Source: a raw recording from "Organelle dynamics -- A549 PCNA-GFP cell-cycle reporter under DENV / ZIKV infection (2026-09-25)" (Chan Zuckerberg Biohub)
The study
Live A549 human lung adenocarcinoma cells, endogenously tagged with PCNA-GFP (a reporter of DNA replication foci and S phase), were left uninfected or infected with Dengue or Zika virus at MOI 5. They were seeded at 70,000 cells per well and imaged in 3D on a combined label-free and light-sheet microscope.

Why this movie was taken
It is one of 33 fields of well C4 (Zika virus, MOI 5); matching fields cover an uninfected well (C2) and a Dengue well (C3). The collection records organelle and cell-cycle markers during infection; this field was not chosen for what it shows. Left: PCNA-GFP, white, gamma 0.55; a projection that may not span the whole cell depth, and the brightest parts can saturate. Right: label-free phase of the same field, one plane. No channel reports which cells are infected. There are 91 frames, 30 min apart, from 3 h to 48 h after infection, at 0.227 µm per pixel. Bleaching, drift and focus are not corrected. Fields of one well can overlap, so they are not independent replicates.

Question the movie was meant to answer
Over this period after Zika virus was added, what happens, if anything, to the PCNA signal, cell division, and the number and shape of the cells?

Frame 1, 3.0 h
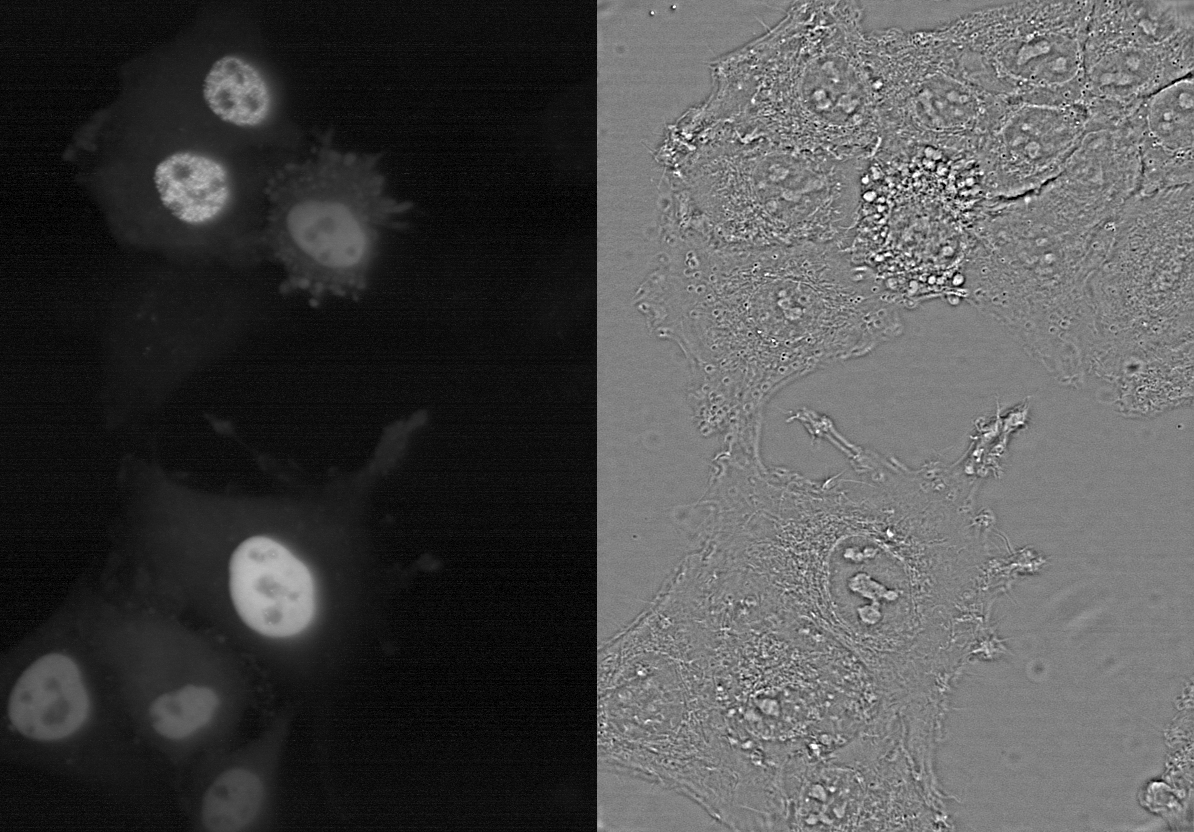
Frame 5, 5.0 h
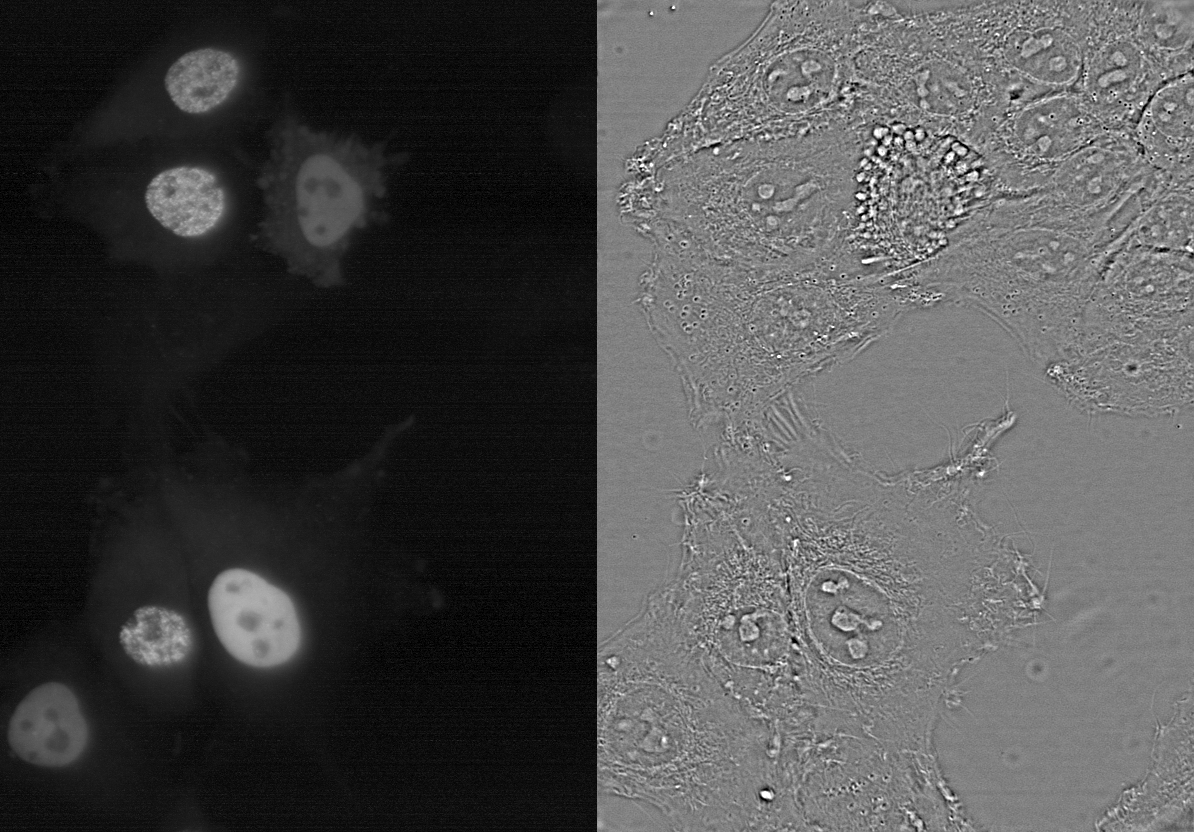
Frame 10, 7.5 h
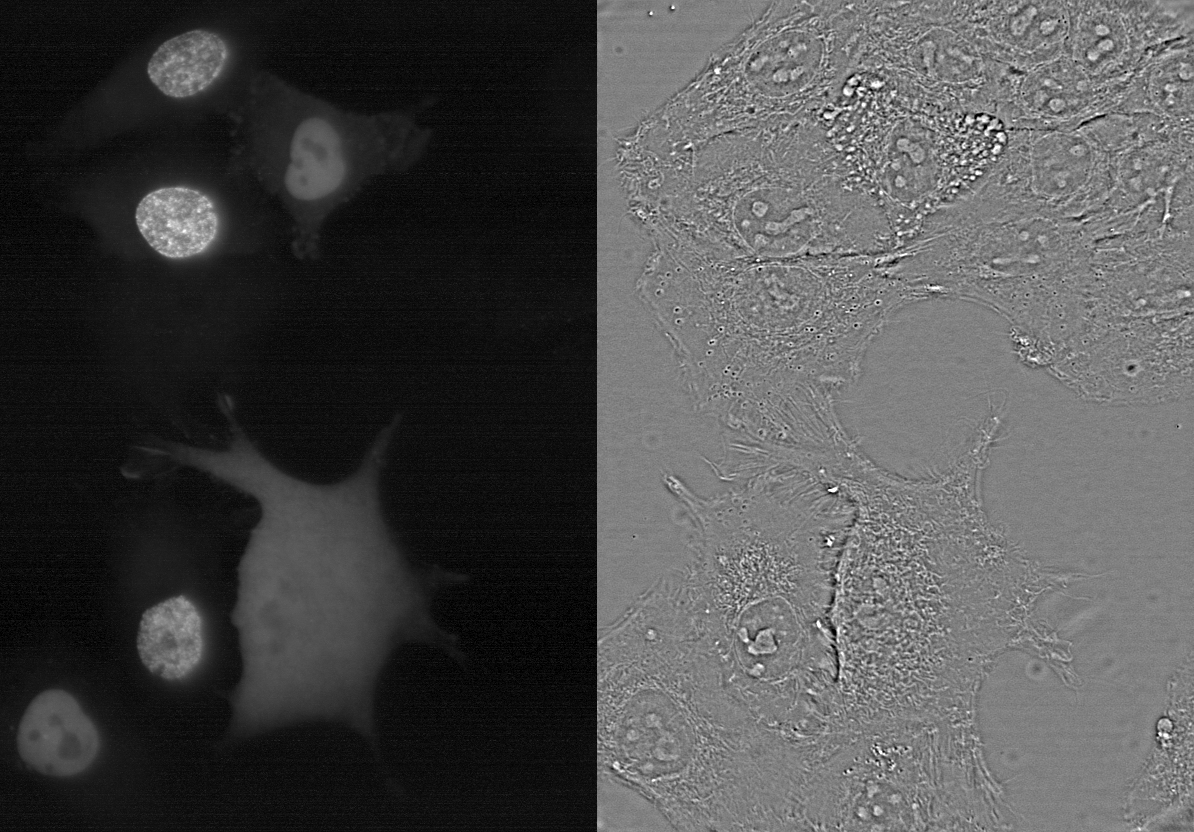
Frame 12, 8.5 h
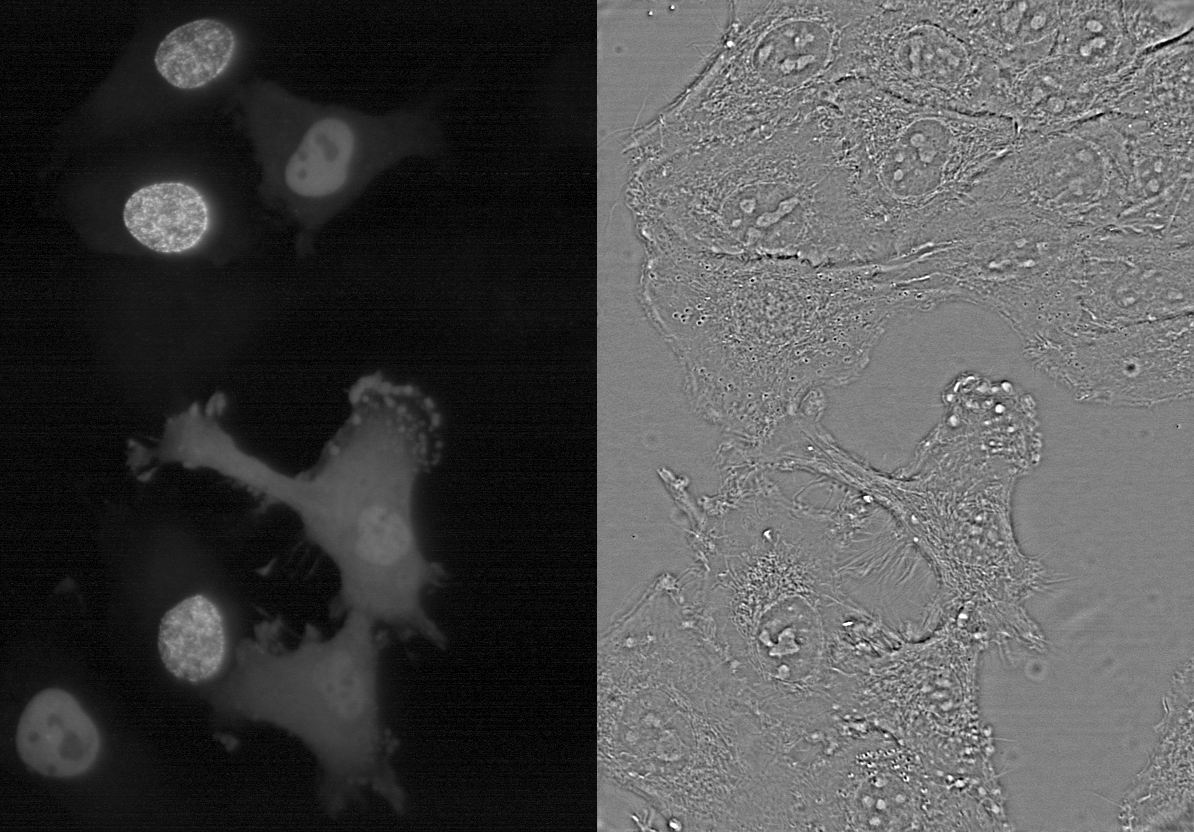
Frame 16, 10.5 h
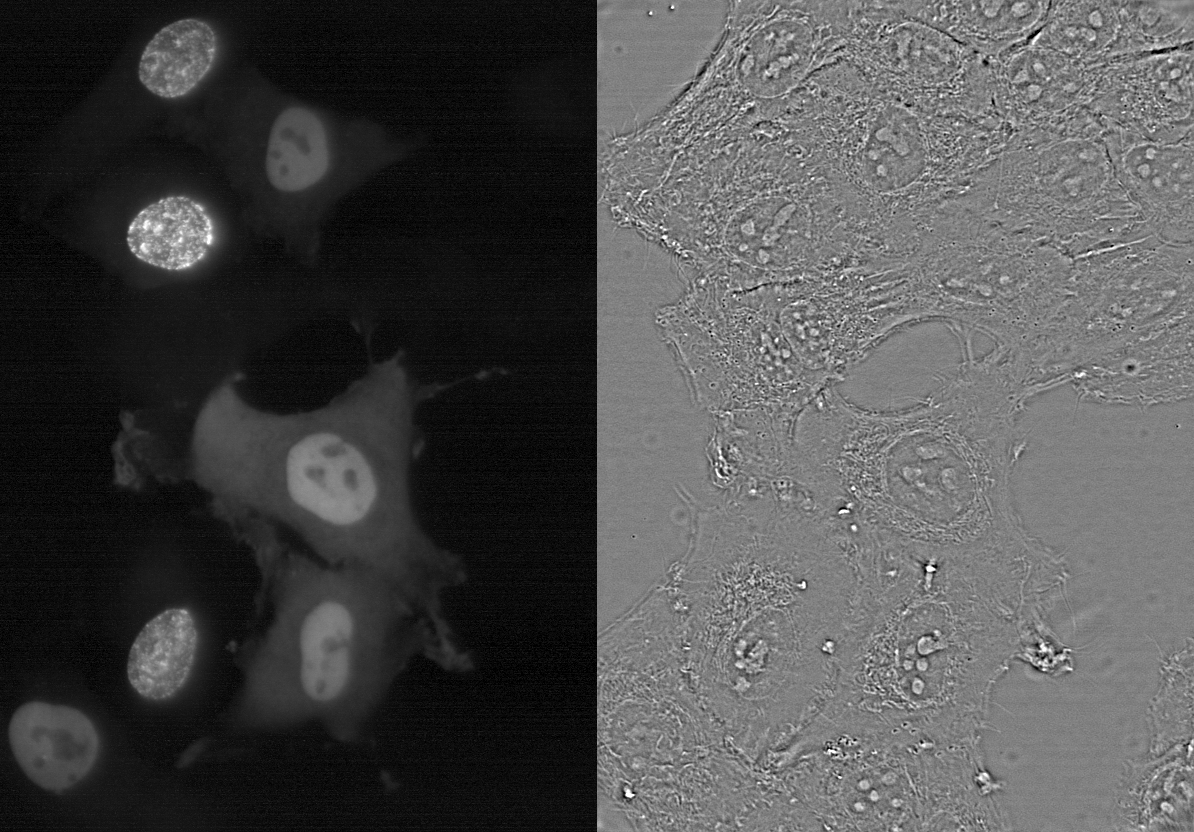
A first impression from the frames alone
Tagged cells that replicated or divided died, while the two that never showed S phase survived. Seen in frames: the tagged lineages seen in S phase or mitosis all end in collapse. These are both daughters of the 8 h division (27 h; about 43.5 h, probable), both daughters of the 14-15 h division, their upper neighbour after mitosis, the cell that entered S at 4.5 h, and the bottom S-phase cell. The two tagged nuclei that stay smooth from 3 h remain intact at 48 h. The notes say no single cycle stage explains the deaths, but cycling versus not cycling does separate the tagged cells. Inference: replicating cells may be more permissive or more sensitive to virus or stress, or the quiet cells may be uninfected. Against a simple rule, GFP-poor cells still divide late, the sample is about seven against two, related cells are not independent, and the survivors began dimmer, so they may have taken less light damage.

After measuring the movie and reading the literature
Resting cells also die in Zika wells
In this one field the tagged cells seen copying DNA or dividing died and two quiet cells lived, but two of the four quiet tagged cells followed across the Zika fields died, so staying quiet did not reliably protect a cell.

What is missing comes first: no channel shows infection, so its role in any death here is inferred, and the counts are small.

The first reader saw that tagged cells that replicated or divided died while two quiet cells lived. This field does look like that: 5 of 5 replicating or dividing lineages end in collapse, one daughter only probably, and 2 of 2 smooth cells that stay in view live. The survivors' nuclear texture stays low from 3 to 48 h, while the same measure rises well above it in neighbouring S-phase nuclei. A third smooth cell leaves early, fate unknown, and both daughters of the 8 h division were quiet for many hours before their collapse.

The explanation, that cycling decides fate, fails elsewhere. Counting the tagged cells I followed that were smooth from the first Zika frame, 2 of 4 died. In field 0191 one fragments at 32.5 h, before the daughters of its replicating neighbour. In 0289 one collapses at 41 h. In Dengue a smooth nucleus fragments at about 20 h, and another, smooth since it entered the field, dies at about 42 h. The converse is weaker: in Zika field 0257 two cells replicate and divide, and two progeny clearly remain spread at 48 h with a third at the edge, but they look abnormal and were followed for under 20 h. In mock, tagged cells replicate and divide without visible collapse, although isolated rounded granular bodies appear in phase. I showed no mock cell to stay quiet throughout, so mock does not test quiet survival.

Could the processing make this? The projection may miss depth, but S-phase foci and sharp nucleoli are visible in the same frames, clipping is nearly absent, and collapse also shows in phase. Excerpting matters more: a narrow field of seven lineages, sorted after the outcome (p = 0.048 at best), can give a clean split by chance. The fixed start also hides any S phase before 3 h.

Against my reading: half of the quiet Zika cells lived, more than among cycling ones, and the two that lived were dimmer than the two that died. A modest protective effect, or light damage added to infection, remains open. Brightness alone fails, since bright mock nuclei live and a dim quiet Dengue cell dies.

The nearest paper opened, PMC5826272, reports no apparent effect of cycle phase on dengue RNA abundance. Zika-linked faulty mitosis is known in neural progenitors (PMC9093132; PMC5180086). Nothing new is established here.

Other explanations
1. Cycling raises risk or hastens death without being a rule. For: main-field split; most cycling Zika lineages die; 2 of 4 quiet Zika cells live. Against: 2 of 4 quiet Zika cells and 2 of 2 quiet Dengue cells die, one before its cycling neighbours' daughters. About 17%; needs infection staining and all fields.
2. Phototoxicity tied to PCNA-GFP brightness. For: survivors C and F are dim (median linear 0.14-0.22 and 0.12-0.17) and the quiet Zika cells that died are brighter (0.24-0.41; 0.47 falling to 0.30), so among the 4 quiet Zika cells brightness does separate the outcomes. Against: mock nuclei at about 0.3-0.7 live; one quiet Dengue cell as dim as the survivors (0.11-0.18) died; E began at 0.16 and died. About 5% alone; light combined with infection is not excluded.
3. Mitotic catastrophe. For: two upper lineages collapse about 6-8 h after mitosis with poor nuclear re-formation; lobed daughters. Against as sole cause: E dies without an observed mitosis and quiet cells die. Mock daughters are also lobed or oddly shaped, so lobing is not specific. May explain some deaths.
4. Survivors uninfected. Compatible, untestable here.
5. Artefact of focus, bleaching, clipping or projection: see report; unlikely.

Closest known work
Nearest: PMC5826272 (opened passages), single-cell virus-inclusive RNA-seq of dengue/Zika. Fig 2 supplement 4 caption: cell-cycle phase does not appear to affect intracellular dengue RNA abundance; cites Helt and Harris 2005 as agreeing (not opened). Same: asks whether cycle stage governs infection, leaning negative. Differs: virus RNA rather than survival, dengue for that panel, no lineage tracking. Left as new here: nothing established; only a failed single-cell survival rule.
PMC9093132 (opened passages): Zika mitotic catastrophe in neural progenitors; no quiet v cycling survival comparison in the passages read.
PMC5180086 (opened passages): live imaging of Zika-infected neural progenitors, aberrant mitosis and progeny death; no quiescent comparison in the passages read.
PMC7349056 (opened passages): Zika in A549; at low dose wild-type cells were protected by RIG-I and knockouts died; no cell-cycle survival analysis in the passages read.
PMC6691766 (abstract only): differentiated progenitors less susceptible to Zika infection and death.

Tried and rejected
Automated nuclear tracking for survival: swapped cells after collapse or contact (main B_S and E; 0191 Q1 after about frame 28), so fates were read by eye and Q1 re-measured by hand. Brightness as the sole separator: rejected by the dim quiet Dengue death, E's dim start and bright mock survivors, though it fits the four quiet Zika cells. A pooled test was not made: lineages leave the frame, daughters are related, fields of one well can overlap. Late GFP-poor mitoses were checked only for immediate collapse. Field 0353 and two mock fields were not opened.

